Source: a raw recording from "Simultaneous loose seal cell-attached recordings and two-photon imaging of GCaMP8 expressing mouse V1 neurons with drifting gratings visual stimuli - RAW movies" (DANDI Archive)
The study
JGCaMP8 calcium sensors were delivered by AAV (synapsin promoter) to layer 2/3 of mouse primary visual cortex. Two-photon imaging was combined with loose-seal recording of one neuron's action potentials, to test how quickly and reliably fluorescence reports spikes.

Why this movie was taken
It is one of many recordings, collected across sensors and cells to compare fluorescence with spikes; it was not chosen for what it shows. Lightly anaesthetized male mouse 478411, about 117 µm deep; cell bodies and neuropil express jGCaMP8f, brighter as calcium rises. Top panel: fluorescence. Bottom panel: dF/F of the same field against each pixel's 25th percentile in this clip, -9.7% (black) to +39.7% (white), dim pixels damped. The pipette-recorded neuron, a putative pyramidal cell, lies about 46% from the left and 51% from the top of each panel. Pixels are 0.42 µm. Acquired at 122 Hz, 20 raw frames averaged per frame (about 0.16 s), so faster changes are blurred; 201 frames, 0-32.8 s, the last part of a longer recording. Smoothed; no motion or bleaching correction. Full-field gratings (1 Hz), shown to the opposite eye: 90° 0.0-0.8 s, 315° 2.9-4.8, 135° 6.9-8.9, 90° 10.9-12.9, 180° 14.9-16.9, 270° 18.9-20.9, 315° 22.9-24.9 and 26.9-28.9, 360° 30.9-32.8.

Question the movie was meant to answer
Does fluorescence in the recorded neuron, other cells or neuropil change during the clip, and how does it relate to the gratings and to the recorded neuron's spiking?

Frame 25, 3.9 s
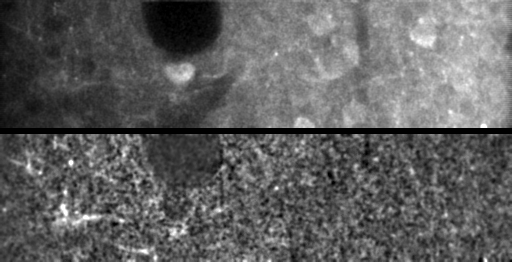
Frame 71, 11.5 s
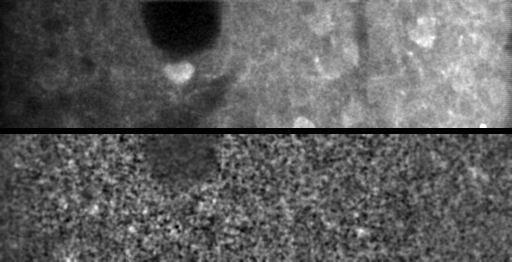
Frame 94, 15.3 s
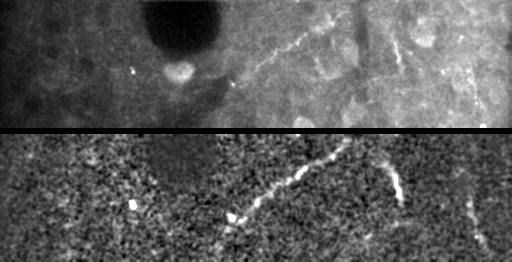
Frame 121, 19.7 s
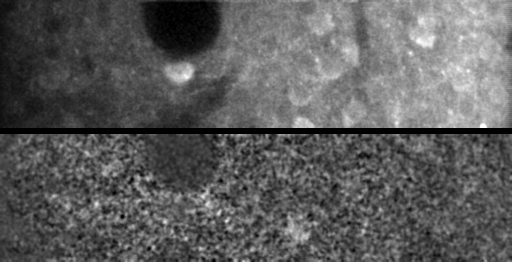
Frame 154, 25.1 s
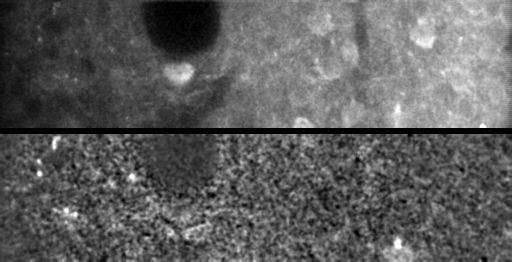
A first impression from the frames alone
Rare event: several widely separated neurites light up together once. Seen: at 15.3 s, about 0.4 s into 180°, a long beaded process, at least two segments beyond the thin vessel and a compact spot across the large vessel all carry near-saturating dF/F. They are dark just before, gone within about 0.8 s, and do not return in any later sheet frame, including the 360° grating of the same orientation. Inference: the segments could be one arbor crossing the plane, so a single cell may have fired a strong burst. Independent fibres recruited together are the alternative. The event is the largest and most extended in the clip and occurs once under a stimulus that should drive tuned cells repeatedly.

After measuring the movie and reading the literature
Scattered fibre segments flash together once
In one mouse visual cortex movie, a 55-micrometre fibre, two other fibre segments and two tiny spots spread over about 150 micrometres lit up together in one sixth of a second, about 0.3 s into one visual stimulus; the simplest but unproven account is that most belong to one neuron outside the picture that fired briefly.

What cannot be tested comes first. Whether these fibres belong to one neuron needs raw 122 Hz frames, the rest of the session or a z-stack, and none is available. The only internal alternative, correlation between segments outside the event, was near zero and uninformative.

What is seen is solid. About 0.3 s after a 180 deg grating appeared, five structures flashed: a 55 um beaded process beside the dark vessel, two arched segments beyond the thin vertical vessel, a bright spot at the long process's lower end, and a spot left of the recorded soma. Frame 94 holds 15 suprathreshold components (fragments of these structures); no frame outside the event exceeds three, and the contrast survives four thresholds. The other seven grating onsets reach at most three. Local dF/F peaks at 0.2-0.3 in shafts and 0.7-0.8 in spots. Drift stays within 0.35 pixel and background structure is unchanged. Averaging twenty raw frames cannot create the flash, but it can hide asynchrony. The excerpt is the last 32.8 s of a session, so 'once' holds only for this clip.

Two corrections: 'near-saturating' describes the display, which clips at 39.7%; and a weak partial activation may occur at 1.6 s on a blank screen (5 of 7 ROIs at 2 SD or more; suggestive).

The cause is inferred. In 5 of 5 shaft ROIs a simple model gives onsets consistent with one time; across all 7, jitter of 20 ms is disfavoured but 10 ms is not. In one other movie, a visible neuron and its own process brighten in the same frame, the process fading faster. A brief burst in an out-of-plane neuron is therefore the simplest account for the shafts, at about 55%. The recorded neuron is excluded: no spikes, no transient.

Against it: the field brightens at the same onset, 180 deg was shown only once, no parent soma is seen, and the two spots decay about twice as slowly (1.59 v 0.85, 6.9 errors), so they may have another source. Mass co-activation is not unique either: two of five other movies have frames with 8-12 components.

The nearest known work is PMC6974354, where branches of single V1 layer 5 neurons light up together. Disconnected segments of one cell are also known (PMC12121936). What is left as new is one more, unidentified example in layer 2/3. The source paper, in the passages read, notes fast transients in small processes but not this event.

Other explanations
1. Separate, similarly tuned fibres recruited together by the 180 deg onset (about 30%). For: ~0.3 s latency, field-wide rise, two decay classes; 10 ms jitter not excluded. Against: the other 7 onsets recruit at most 3 components; but 180 deg was shown only once, so tuning alone could explain this.

2. One arbor for the shafts, a second source for the two spots (about 25-30%; included in the 55% for shafts). For: 6.9-error decay difference, slightly earlier spot onset. Against: all 7 onsets still fit one time (p 0.25); brighter boutons or spines could decay more slowly in the same cell.

3. Local dendritic spike without somatic firing (about 10%). For: no soma seen. Against: segments over 100 um apart; the soma is simply not in the plane.

4. Motion, depth shift, splice or scaling (<2%). Against: drift within 0.35 px, structure correlation unchanged, transient-like decay over several frames. The 20-frame averaging cannot create the flash, but it can make asynchronous onsets look simultaneous.

5. Recorded neuron's own neurites (<3%). Against: no spikes, no somatic transient.

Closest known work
Nearest: PMC6974354 (opened). Same - V1, drifting gratings, ~120 Hz two-photon; separate tuft branches of one neuron in one field are highly correlated (r = 0.92) and the vast majority of transients are global. Differs - layer 5, awake, sparse labelling with known identity, GCaMP6. What is left as new here: only one further, unidentified example with jGCaMP8f in layer 2/3 under light anaesthesia.
PMC10244179 (opened): global and local dendritic events in traced layer 5 neurons. Differs - identity known; local events cover a short branch stretch.
PMC12121936 (opened): one neuron's axon or dendrite can appear as disconnected, distant ROIs, grouped by correlation over many events. Differs - hippocampal axons; many events rather than one.
PMC10156610 (opened): dendritic calcium propagation about 60-120 um/ms, so one arbor would look simultaneous at this resolution. Differs - OGB-1, single labelled neuron.
PMC10060165 (source, opened): fast transients in small processes and strong neuropil; no such event described in passages read.

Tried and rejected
Drift, clipping, duplicate-frame and focus checks: negative. Search for a co-active soma-scale blob at frames 94-96: noisy blobs at the dim left edge and frame borders only. The 'hook' at x 380-415, y~90 is weak (z 6.5) and also active at frames 23 and 144; dropped. Event-excluded correlations near zero, uninformative. Bead spacing: 10 peaks over 55 um, but brightness CV 0.31 equals R1's 0.30, so 'beaded' does not show it is an axon. A spot-before-shaft lead: not significant under a common-onset test. Uniqueness of mass co-activation across movies: not upheld, since 2 of 5 others reach 8-12 components. Two scripts failed (import; a check, array size; the latter part rerun as).

